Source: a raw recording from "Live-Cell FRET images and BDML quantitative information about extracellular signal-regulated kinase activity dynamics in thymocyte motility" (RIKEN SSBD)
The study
The authors use two-photon time-lapse imaging of mouse T-lineage cells carrying a nuclear FRET biosensor for ERK (Lck-EKAREV-NLS) to study ERK activity and cell motility in lymph node, intact thymic lobe and thymic slices.

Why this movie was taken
It is one of several overlay recordings of sorted thymocytes with or without the MEK inhibitor U0126; control and inhibitor recordings were made on different dates. This is a control: sorted CD4 single-positive thymocytes, no inhibitor, seeded onto a living slice of unlabelled C57BL/6 thymus. Region: medulla according to the paper and raw file name (the archive title says cortex). Green is CFP + FRET, magenta red-channel autofluorescence, blue probably collagen second harmonic (channel identities inferred). Labelled cells are few, smooth green discs about 5-7 µm across, sometimes dim; most signal is inferred host autofluorescence: white or magenta bodies (dendritic cells according to the paper) and small green specks or granular clusters. Colour and brightness do not report ERK activity. Maximum projection of 11 planes 3 µm apart, so cells can enter or leave in depth; drift is uncorrected. Excitation 840 nm; 10 frames about 33.6 s apart, 0 to 5.0 min; field 127 µm wide.

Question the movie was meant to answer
How do untreated CD4 single-positive thymocytes move, if at all, within the thymic slice?

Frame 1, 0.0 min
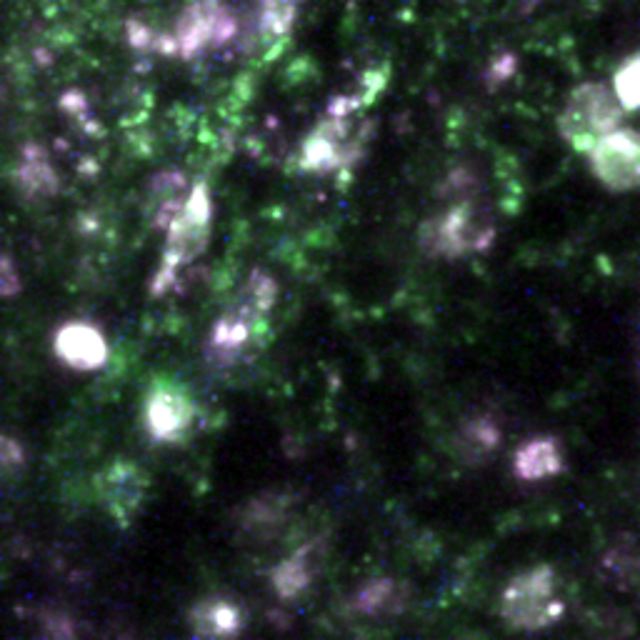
The thymic medulla is where CD4 single-positive thymocytes, already positively selected, spend their last days before export. In other work, thymocytes speed up to about 12-16 µm/min after positive selection, and single-positive cells spend about 4-5 days scanning the medulla (PMC4528182). CCR7 draws them in and speeds them up, actomyosin drives them, and they pause to scan dendritic cells and medullary epithelium for self-peptide on MHC class II. Strong recognition can delete a cell or divert it to the regulatory lineage. TCR and chemokine receptors both feed the Ras-MEK-ERK pathway, so the study asks whether ERK tunes this motility. With no U0126 here, MEK can signal normally, and this recording supplies the baseline of movement; it does not read ERK activity.

At the start, the host stroma dominates. Large autofluorescent cells, dendritic cells according to the paper, include rounded bodies 10 µm or more across and one spindle-shaped cell about 25 µm long, probably stretched between its neighbours. Their bright granules are probably lysosomal or lipofuscin-like material. The dark spaces between are presumably packed with unlabelled host thymocytes, so the tissue is crowded rather than empty. Seeded thymocytes are hard to identify. Two diffuse CFP + FRET patches come near nuclear size, one between the very bright round cell and its round neighbour, the other beside a strand of granules near a large dendritic cell. Both also show in the red channel at about half the strength, as the host specks do, so they are probably autofluorescent. A smooth nucleus that changes position against this stroma would reveal a crawling cell; one frame cannot show that.

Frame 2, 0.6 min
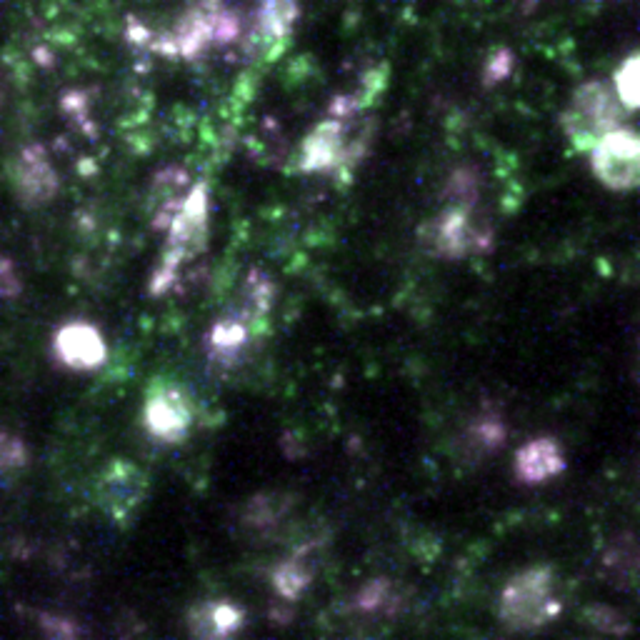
The medullary stroma holds its position over this half minute, and no seeded thymocyte can yet be seen crawling through it. At the 10 µm/min reported elsewhere, a CD4 cell would have moved about 5-6 µm, roughly its own width. No smooth nucleus shows such a step: the small bright specks and clusters keep their arrangement around the spindle-shaped cell, which supports reading most of them as host material. Labelled cells could still be paused, too dim to recognise, or outside the imaged depth, so this does not show that CD4 cells are immobile.

The host cells are less static inside. In one large presumed dendritic cell, a compact bright area about 6 µm across becomes broader and wedge-shaped while the cell stays put. Its granules may be shifting along the cytoskeleton, or the cell body may be reshaping as it probes its neighbours, but a small tilt or depth shift in the projection could look similar.

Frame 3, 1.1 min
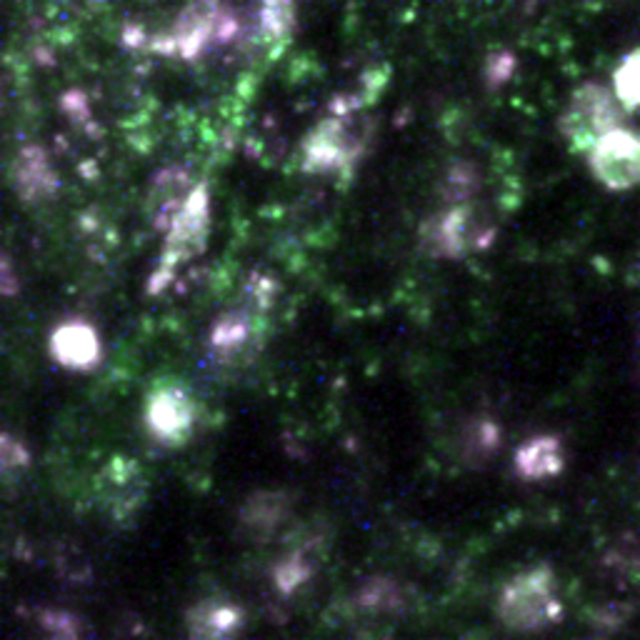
The medullary stroma remains anchored, and a second half-minute passes without a recognisable CD4 thymocyte crawling through it. The spindle-shaped cell keeps both tips in place, probably held by adhesions to its neighbours, while its bright contents spread more evenly along the body.

The very bright round cell below it shifts about 1 µm away from the spindle cell and changes outline slightly. This is probably local jostling or cortical reshaping, far short of the roughly 5 µm step expected of a fast medullary thymocyte. Its intense signal across channels also fits a host cell better than a biosensor-marked nucleus.

The wedge-shaped bright area noted earlier has become dimmer and less compact, so it now looks more like fluctuating internal contents or focus than a progressive extension. Granules also change their pattern in other stationary presumed dendritic cells, consistent with vesicle traffic inside cells that are not migrating.

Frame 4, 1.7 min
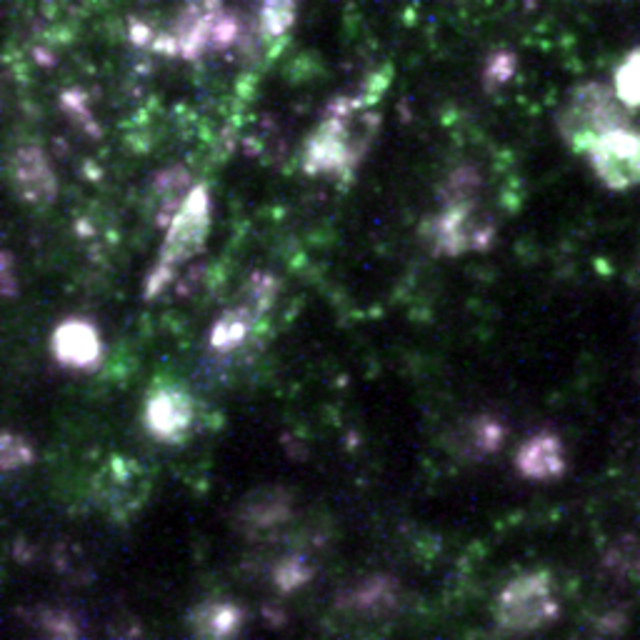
The medullary stroma still holds its framework while the contents of its cells rearrange, and no CD4 thymocyte can be identified making a crawling step. The spindle-shaped cell stays about 25 µm long with both tips in place. Its signal now fills a smoother, more continuous body, so it looks anchored rather than migrating.

Beside its lower end, a neighbouring cell's paired granules become brighter and more distinct without moving away. These could be lysosomes clustering or turning into view, although a slight focus change would do the same. Near the spindle cell's upper end, separate spots now look like a short streak, too granular to call a thymocyte nucleus.

The very bright round cell shows no further displacement, which favours jostling over migration for its earlier 1 µm shift. Small compact specks brighten elsewhere, but they are narrower than the expected nuclei and do not travel, so they remain probable host material. After 1.7 min, thymocyte motility remains unmeasured here rather than shown to be absent.

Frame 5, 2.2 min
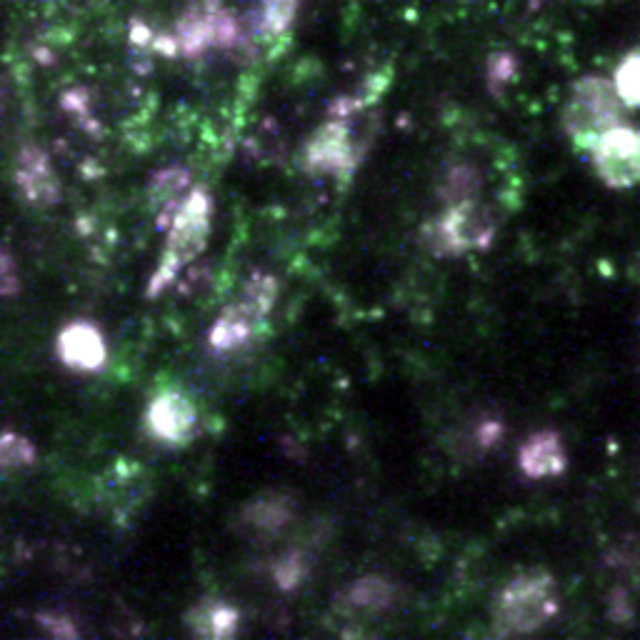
The medullary stroma keeps its layout, and no CD4 thymocyte can be identified making a crawling step. The very bright round cell below the spindle cell moves about 1.3 µm, back toward the spindle cell, and ends within about 0.3 µm of where it stood at the start. That there-and-back movement is a wobble, not migration. Its round neighbour shifts only about half as far, in partly the same direction, while cells across the field shift less. Local give in the slice may therefore explain part of the movement, and jostling or cortical reshaping the rest.

The spindle-shaped cell keeps its length and orientation, but its contents look granular again, with separate bright spots along the lower half. The smoother filling at 1.7 min was therefore transient: probably vesicles moving inside an anchored cell, or a small focus change. In its neighbour, one of the paired granules dims and the pair sits almost 1 µm further apart, about 4.2 µm instead of 3.4 µm.

A compact speck about 2 µm wide appears beside a rounded granular host cell. It is too small for a biosensor-marked nucleus in full view, and probably came in from another depth.

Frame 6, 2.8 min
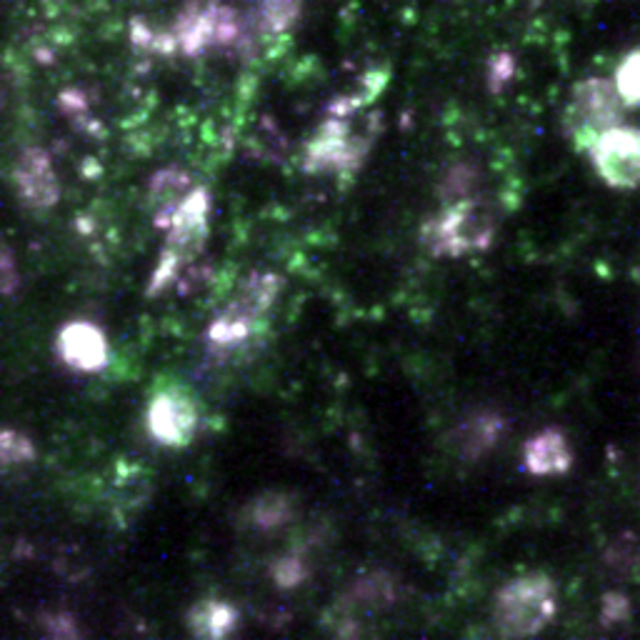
The medullary stroma remains anchored, and no CD4 thymocyte can be identified crawling through it. No smooth nucleus appears or makes a step of 5 µm or so. The compact speck beside the rounded granular host cell loses more than half its brightness but is still present, about 1.5 µm from where it appeared. Small debris or a vesicle changing depth would look like this, and it remains too small to be a labelled nucleus.

The host cells' contents keep reshuffling within fixed outlines. The spindle-shaped cell holds both tips while the separate spots in its lower half merge into a streak, reversing the previous change. This back-and-forth suggests local vesicle movement or focus changes rather than sustained transport. The dimmed one of the neighbour's paired granules brightens again and the two sit closer to level, so they probably tilted or moved slightly within the cell.

The rounded granular cell shifts about 1 µm, too little to separate crawling from tissue give.

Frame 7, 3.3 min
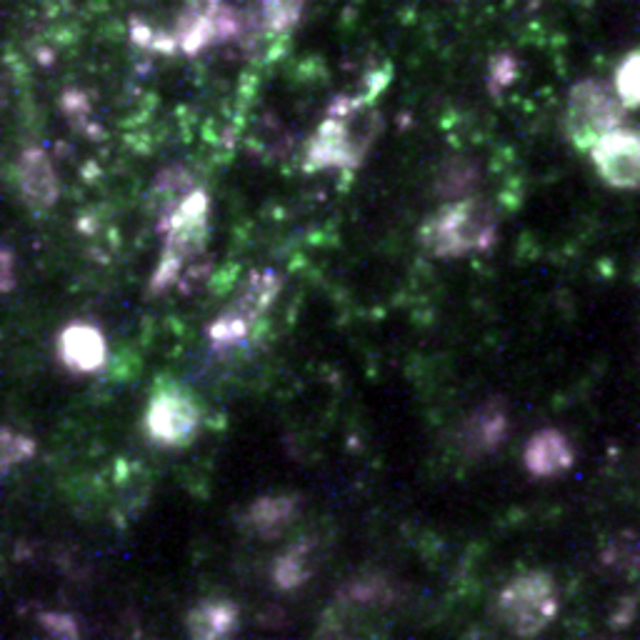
The medullary stroma stays anchored, and still no CD4 thymocyte can be identified crawling through it. One cluster of about nuclear size, 6 µm across, lies between the spindle-shaped cell and its neighbour with the paired granules. It brightens, but in the same place as its dimmer form at 2.8 min, and it resolves into separate granules rather than a smooth nucleus. It is therefore probably host vesicles or debris coming into better view, not an arriving thymocyte.

The spindle cell's lower streak dims and spreads while its upper end stays bright, with no change in the cell's length or orientation. The rounded granular cell and another presumed dendritic cell also lose sharp internal spots, whereas the paired granules stay distinct. Such mixed changes could come from vesicles moving independently within each cell, or from uneven focus changes across the slice.

The rounded granular cell now lies about 2 µm from its starting place, while tissue elsewhere in the field has moved much less. It has crept or been pushed by its neighbours, but far too slowly for the rapid crawling expected of a CD4 thymocyte. The small speck beside it persists.

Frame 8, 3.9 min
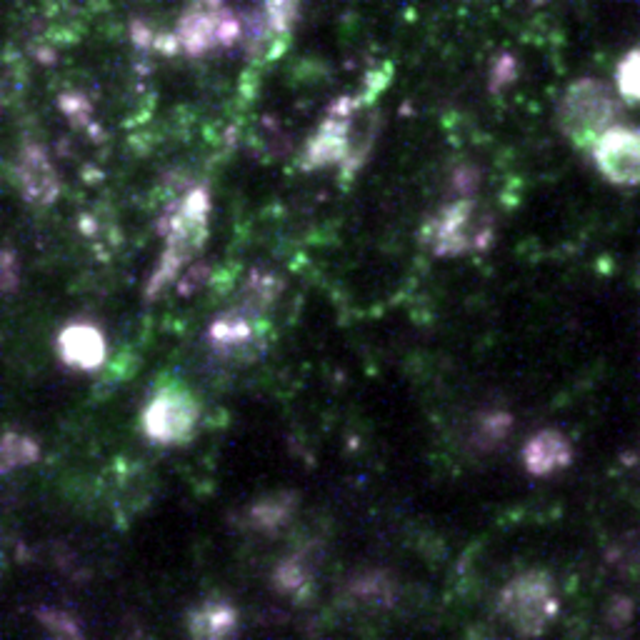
The medullary stroma keeps its framework, and no CD4 thymocyte can be identified crawling through it. The clearest change is in the diffuse CFP + FRET patch between the very bright round cell and its neighbour. It brightens to nearly twice its 1.1 min signal over the tissue around it, but stays within 1 µm of its place. Its red-channel signal rises as well, which fits host autofluorescence coming into focus better than a labelled nucleus arriving.

The granular cluster beside the spindle-shaped cell remains in place and slightly dimmer, which supports reading it as host material. A smoother compact body in the sparse region also stays put, but at about 3 µm across it is small for a whole labelled nucleus, so it gives no secure track.

The spindle cell keeps both tips while its lower half thins to an even, dimmer taper. In its neighbour, the paired granules sit about 0.5 µm further apart as the upper granules fade, perhaps through vesicle movement or a slight turn of the cell.

Specks now line up more clearly as thin arcs around dark spaces, one near mid-field and one between the rounded granular cell and a paler granular cell nearby. These may be slender stromal processes wrapping unlabelled thymocytes, brought out by a small focus change rather than newly extended.

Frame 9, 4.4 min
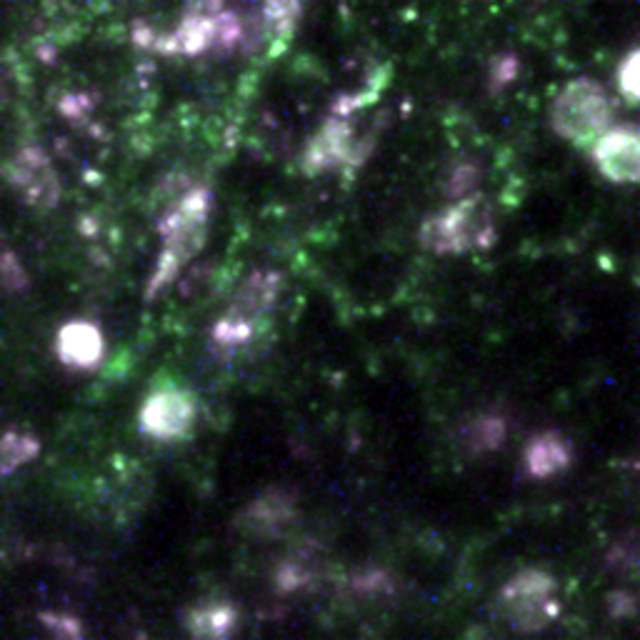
The medullary stroma stays anchored, and no CD4 thymocyte can be identified crawling through it. The granular cluster beside the spindle-shaped cell dims and breaks into smaller specks where it was, with no nucleus leaving the site, which again favours host vesicles or debris over a seeded cell. The diffuse CFP + FRET patch between the two bright round cells keeps its brightness and place.

The spindle cell keeps both tips, but a bright spot returns to its lower half, so the even taper at 3.9 min was another passing state. The paired granules in its neighbour move slightly closer again, undoing part of their recent separation.

The very bright round cell and its round neighbour shift together by less than 1 µm, and this time by similar amounts, which fits give in the slice. The arc between the rounded granular cell and the paler one fades while much of the mid-field arc persists, and a pale round cell about 11 µm across gains a clearer outline. Uneven focus changes probably explain these better than processes growing or retracting.

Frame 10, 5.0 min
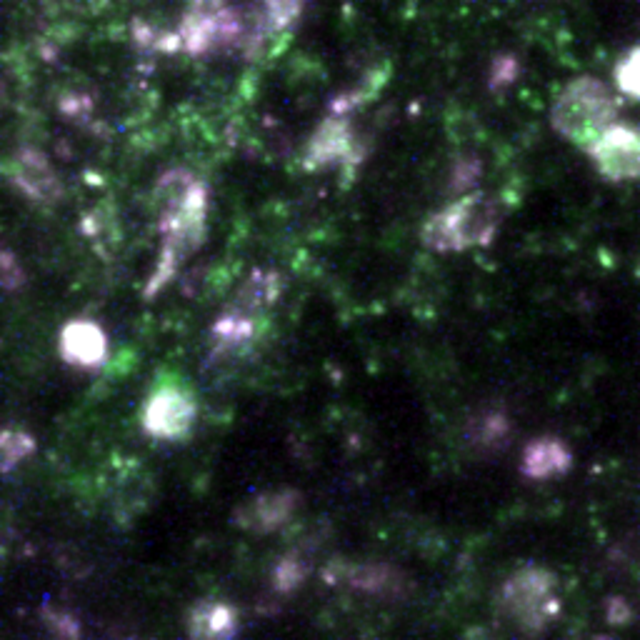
The medullary stroma stays anchored to the end, and no CD4 thymocyte can be identified crawling through it. The nearest match to a labelled nucleus is a smooth CFP + FRET body about 4 µm across, against a presumed dendritic cell at the edge of the field. It brightens and rounds up since 4.4 min with no matching rise in the red channel, as a biosensor nucleus would. It is cut by the field edge and has no later frame, so it could be a seeded cell arriving, one coming into focus, or host material.

The spindle-shaped cell keeps both tips while its lower half again becomes a continuous streak. At its upper end, a diffuse patch sharpens into a curved rim about 8 µm across, perhaps stromal membrane around an unlabelled thymocyte. The neighbour with paired granules shows a faint, tapering tail. A similar faint streak was there from 2.2 to 3.3 min, so this is probably an existing process or fibre returning to focus.

The very bright round cell and its neighbour shift together by under 1 µm, again fitting give in the slice. A speck near the upper granular cell moves about 1.5 µm, but is too small for a whole nucleus.

At 10 µm/min, a CD4 cell would cover about 50 µm of path in this recording. None is seen doing so, but without a secure labelled nucleus, the untreated cells' motility remains unmeasured here, not absent.

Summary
In the thymic medulla, stroma and dendritic cells form a framework in which CD4 single-positive thymocytes, in other work, crawl, pause and scan for self-peptide before export. In this control, MEK is free to signal, but the movie does not read ERK activity.

From 0 to 5.0 min the host framework held its place. The spindle-shaped cell kept both tips and its length of about 25 µm, probably through adhesions, while its lower half alternated between separate spots, streak and even taper (1.1-5.0 min). Granules in other presumed dendritic cells brightened, faded or shifted by about 1 µm, consistent with vesicle traffic but also with focus changes. The very bright round cell moved about 1 µm out at 1.1 min and back at 2.2 min, and shifted with its neighbour at 4.4 and 5.0 min, which fits jostling and give in the slice. The rounded granular cell crept about 2 µm by 3.3 min, more than most of the surrounding tissue, and then stopped advancing. No CD4 thymocyte was securely identified or seen crawling.

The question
This movie does not answer how untreated CD4 cells move. At the 10 µm/min or more reported elsewhere (12-16 µm/min after positive selection, PMC4528182), a cell would step at least 5-6 µm per frame, and no smooth nucleus does so in any of the ten frames. The absence is probably not a matter of the cells being unrecognisable: in another untreated control of the series, labelled nuclei have almost no red-channel signal, and two of them crawled at about 9 µm/min over 4-4.5 min. Here very dim cells, or cells outside the imaged depth, could still be missed. That other recording shows untreated cells can crawl in this preparation; this one measures neither speed nor arrest.

Three candidates stay nearly in place. The CFP + FRET patch between the very bright round cell and its neighbour brightened from 1.1 to 3.9 min and then held, at about 5 µm across. A fainter patch beside the granular strand dimmed. Both show in the red channel at about 40-50% of their CFP + FRET signal, as host specks do, so they are probably autofluorescent. The third, a smooth body about 4 µm across at the field's edge at 5.0 min, brightened without a red-channel rise in the last interval, but is cut off. Movement in depth is lost in the projection.

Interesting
1. The smooth body at the field's edge lies against a presumed dendritic cell and could be a seeded thymocyte making contact. Confidence is low. The patch between the two round cells is probably host material, though a dim thymocyte held there or being cleared is not excluded. Individual z-planes, separate CFP and FRET channels, a wider field, a CD11c reporter and a dead-cell dye would test this.

2. Stromal signal curves around dark spaces of thymocyte size. The rim at the spindle cell's upper end, sharp at 5.0 min, is already traceable at 1.1 and 2.8 min, so it was probably not newly formed. A presumed dendritic cell across the field also borders a dark oval. These could be membranes cupping unlabelled thymocytes, or the cells' own nuclei or vacuoles. Confidence is low to moderate. Membrane and nuclear labels for both partners would decide.

3. Granules rearrange inside cells that stay put. This could be endolysosomal traffic during antigen processing or debris handling. Confidence is moderate for the changes, low for the cause. LysoTracker imaging at finer z and time steps, with and without nocodazole, would separate transport from focus.

